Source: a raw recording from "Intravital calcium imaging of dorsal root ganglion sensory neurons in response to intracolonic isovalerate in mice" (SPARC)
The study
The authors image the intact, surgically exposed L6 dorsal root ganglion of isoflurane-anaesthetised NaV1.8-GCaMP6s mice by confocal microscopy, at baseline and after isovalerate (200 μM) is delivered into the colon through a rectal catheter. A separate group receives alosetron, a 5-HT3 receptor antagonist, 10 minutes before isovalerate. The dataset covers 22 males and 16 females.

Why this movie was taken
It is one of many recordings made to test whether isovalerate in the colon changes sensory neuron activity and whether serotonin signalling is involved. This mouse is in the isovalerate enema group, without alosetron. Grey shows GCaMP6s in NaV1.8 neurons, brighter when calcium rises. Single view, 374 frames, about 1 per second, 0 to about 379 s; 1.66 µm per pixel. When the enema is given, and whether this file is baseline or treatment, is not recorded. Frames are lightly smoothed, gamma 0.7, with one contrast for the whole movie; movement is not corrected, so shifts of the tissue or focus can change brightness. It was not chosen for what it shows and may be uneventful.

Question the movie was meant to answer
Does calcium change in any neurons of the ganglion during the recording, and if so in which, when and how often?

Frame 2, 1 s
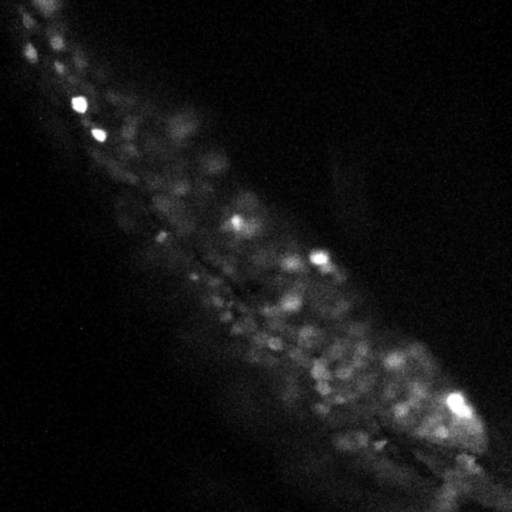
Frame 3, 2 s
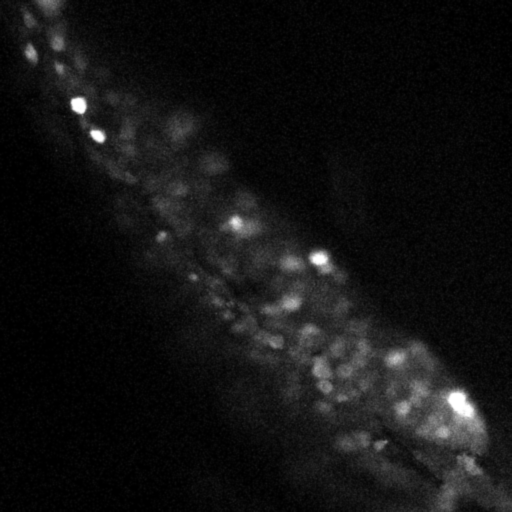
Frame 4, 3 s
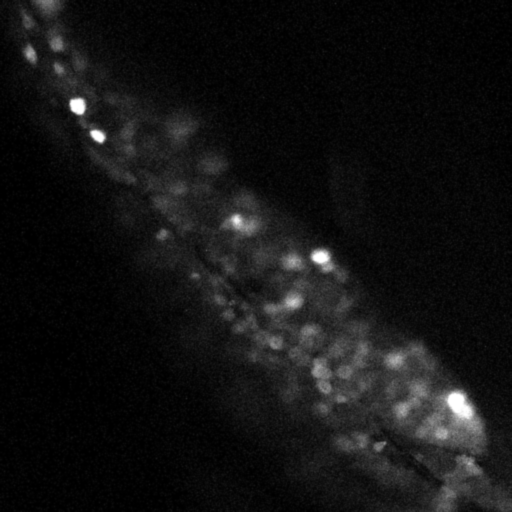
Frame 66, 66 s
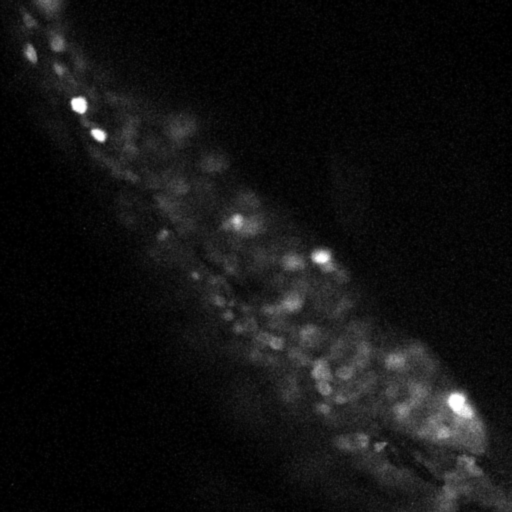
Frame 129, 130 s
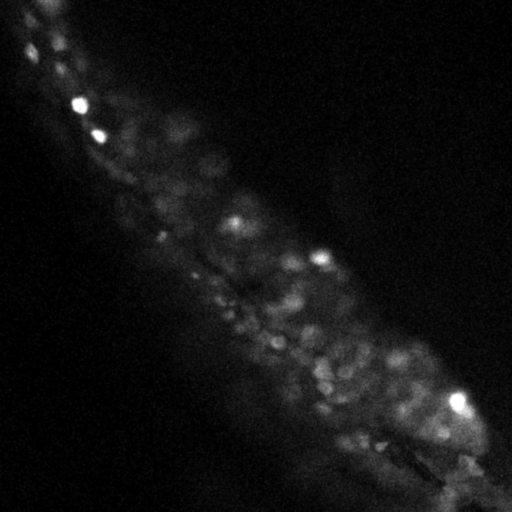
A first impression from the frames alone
One brief volley recruits at least seven neurons with partly shared rises, then does not recur. Seen: at 75 s these somata are near rest; at 86 s the upper column soma is at the display limit and a second soma toward the outer flank is bright, while the touching column cell and most neighbours are level; by 97 s most have settled. The frame-by-frame notes give shared rises near 79 and 86 s. Known: DRG somata are not synaptically connected, so grouped firing needs a common peripheral input or coupling or spread within the ganglion; clustered firing is known in nerve-injured ganglia. Inference: a discrete organ event (colon or bladder contraction, fluid arriving from the catheter) or intraganglionic cross-excitation. The two shared peaks about 7 s apart would fit a repeated mechanical event. The enema time is unknown, so neither isovalerate nor serotonin can be credited.

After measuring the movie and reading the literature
Brief shared burst across scattered gut-level sensory neurons
In one mouse, eight to ten scattered nerve cells in a sensory ganglion that receives input from the colon lit up within about 15 seconds of each other; similar grouped bursts are clear in two of five other recordings, borderline in a third and absent in two, including a second recording of the same mouse, and their cause was not tested.

What cannot be tested comes first: the time of the enema, organ pressure, and which cells serve the colon are not recorded, so the cause of this event is open. What can be tested is whether the cells really rose together.

They did. In the broad half of the ganglion, separate soma-shaped rises appear after motion correction, with corrected peaks of 54% to 252%, while the cell touching the brightest responder changes by 2%. Ten of 26 active sites start within twelve frames and six within three, against about five or six and three expected by chance (p=0.0005). A cautious count is eight or nine neurons. With stricter thresholds and merging the result weakens but holds (p=0.004 to 0.023). Motion at that moment is ordinary, and smoothing or display scaling cannot align cells hundreds of micrometres apart.

The description needs two corrections. The twin peaks belong to four cells only. And the volley is not isolated: a slower group begins at frames 94-105 (8 of 20 sites, tested after seeing it), and at least three members fire again near frames 197-208, although the full volley does not return.

Repeats are mixed. Of five other male movies, two show clear grouped onsets, one is borderline and two show none. The clearest, in another isovalerate male, comes with a shift of the ganglion. The second is an alosetron-group animal with dense ongoing firing, so its grouping is less distinct. The second file of this same mouse is negative, which speaks against a stable property of this ganglion.

My preferred reading, at about even odds, is a shared peripheral input, perhaps mechanical. Onset order is unrelated to distance, but ten cells at one frame per second cannot exclude spread within the ganglion. A response to isovalerate itself is possible; against it, firing falls back within a minute. The alosetron-group movie does not settle the role of 5-HT3 receptors, because it may have been taken before the drug.

The record reports more activity after isovalerate in males. The probable parent paper, Bayrer et al. 2023, could not be opened; a review gives 6.5% responding neurons in males. The nearest paper opened describes synchronised DRG firing after nerve injury, and synchrony evoked by peripheral ATP in naive mice. What remains new is small: one measured instance in L6 neurons of mice prepared for colonic delivery. Its practical point is that grouped onsets should be checked against injection or organ movement before responders are counted as chemical.

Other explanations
1. Chemical response to isovalerate through enterochromaffin serotonin, about 20%. FOR: treatment group; a slower second group at f94-105. AGAINST: dose time unknown; activity is not sustained (events per 30 frames from f20: 3, 9, 14, 4, 4, 4, 8, 2, 4, 0, 3). Grouped firing in an alosetron-group animal would count against a 5-HT3 need only if that file was taken after alosetron, which is not recorded; it therefore does not decide.
2. Intraganglionic spread or cross-excitation (glia, gap junctions, ATP, vessel movement), about 20%. FOR: clustered firing is described in injured ganglia; this ganglion is surgically exposed; onsets are staggered over several seconds. AGAINST: scattered cells, no distance-onset relation, silent touching neighbour. One frame per second and 10 sites cannot exclude it.
3. Chance overlap of independent firing, about 5%. AGAINST: p=0.0005; 0.004-0.023 under strict merging. The circular-shift test assumes stationary rates; a slow rise in everyone's rate would also reject it.
4. Motion, focus or light bleeding, about 5%. AGAINST: controls flat, no shift, 25-px merging. Bleed may inflate cells next to the saturated column soma: (346,360), 49 µm away, co-peaks with it at f79, f89 and f197.

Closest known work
NEAREST OPENED: PMC9908980 (passages). Same: in vivo synchronised activity of DRG neurons; peripheral ATP synchronises DRG neurons in naive mice, DRG-applied BzATP significantly less. Differs: spared nerve injury, synchrony as pairwise correlation, not gut. Left as new: only that a brief grouped onset occurs in L6 NaV1.8 neurons of mice prepared for colonic delivery, without a recorded trigger.
- PMC6513768 (opened passages): GCaMP6f imaging of L6 colorectal afferents; shared distension or flow drives many somata. Differs: ex vivo, controlled stimuli.
- PMC12140901 (abstract only, NOT opened): clustered firing of adjacent neurons in nerve-injured ganglia, vascular Piezo2 trigger. Here cells are scattered and no nerve injury was intended.
- PMC11017743 (opened passages): spontaneous GCaMP6s transients in L4 DRG; no synchrony in the passages read.
- PMC3791392 (opened passages): stretch makes many varicosities of single rectal afferents fire together; endings, not somata.
- PMC13257258 (opened passages): review summarising the parent study.

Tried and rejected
- Motion or focus artefact: registration, control cells, motion amplitude.
- Chance overlap: rejected by shifted traces; same test negative in two movies.
- Double-counting one bright soma: result holds, weaker, with 25-px merging.
- Outward spread from the column soma: onset against distance rho -0.30, p=0.41; not supported, low power.
- Breathing as trigger: period about 3.2 frames at the volley, 3.5 before, 3.1 after.
- Repetition of the full volley: none significant.
- Use of the alosetron movie to rule out 5-HT3 signalling: withdrawn, protocol step unknown.
- COULD THE FILE PREPARATION HAVE MADE IT? No projection or averaging across frames is described and all 374 frames were analysed, so excerpting did not. Light spatial smoothing can only join near neighbours; sites are up to 375 µm apart. Gamma and display saturation distort amplitudes (column soma is clipped), not onset timing at this scale. Single-plane imaging cannot exclude a small focus change, but static bright cells stayed flat.
- A check returned no output and was split and rerun.
- Parent paper text not found.

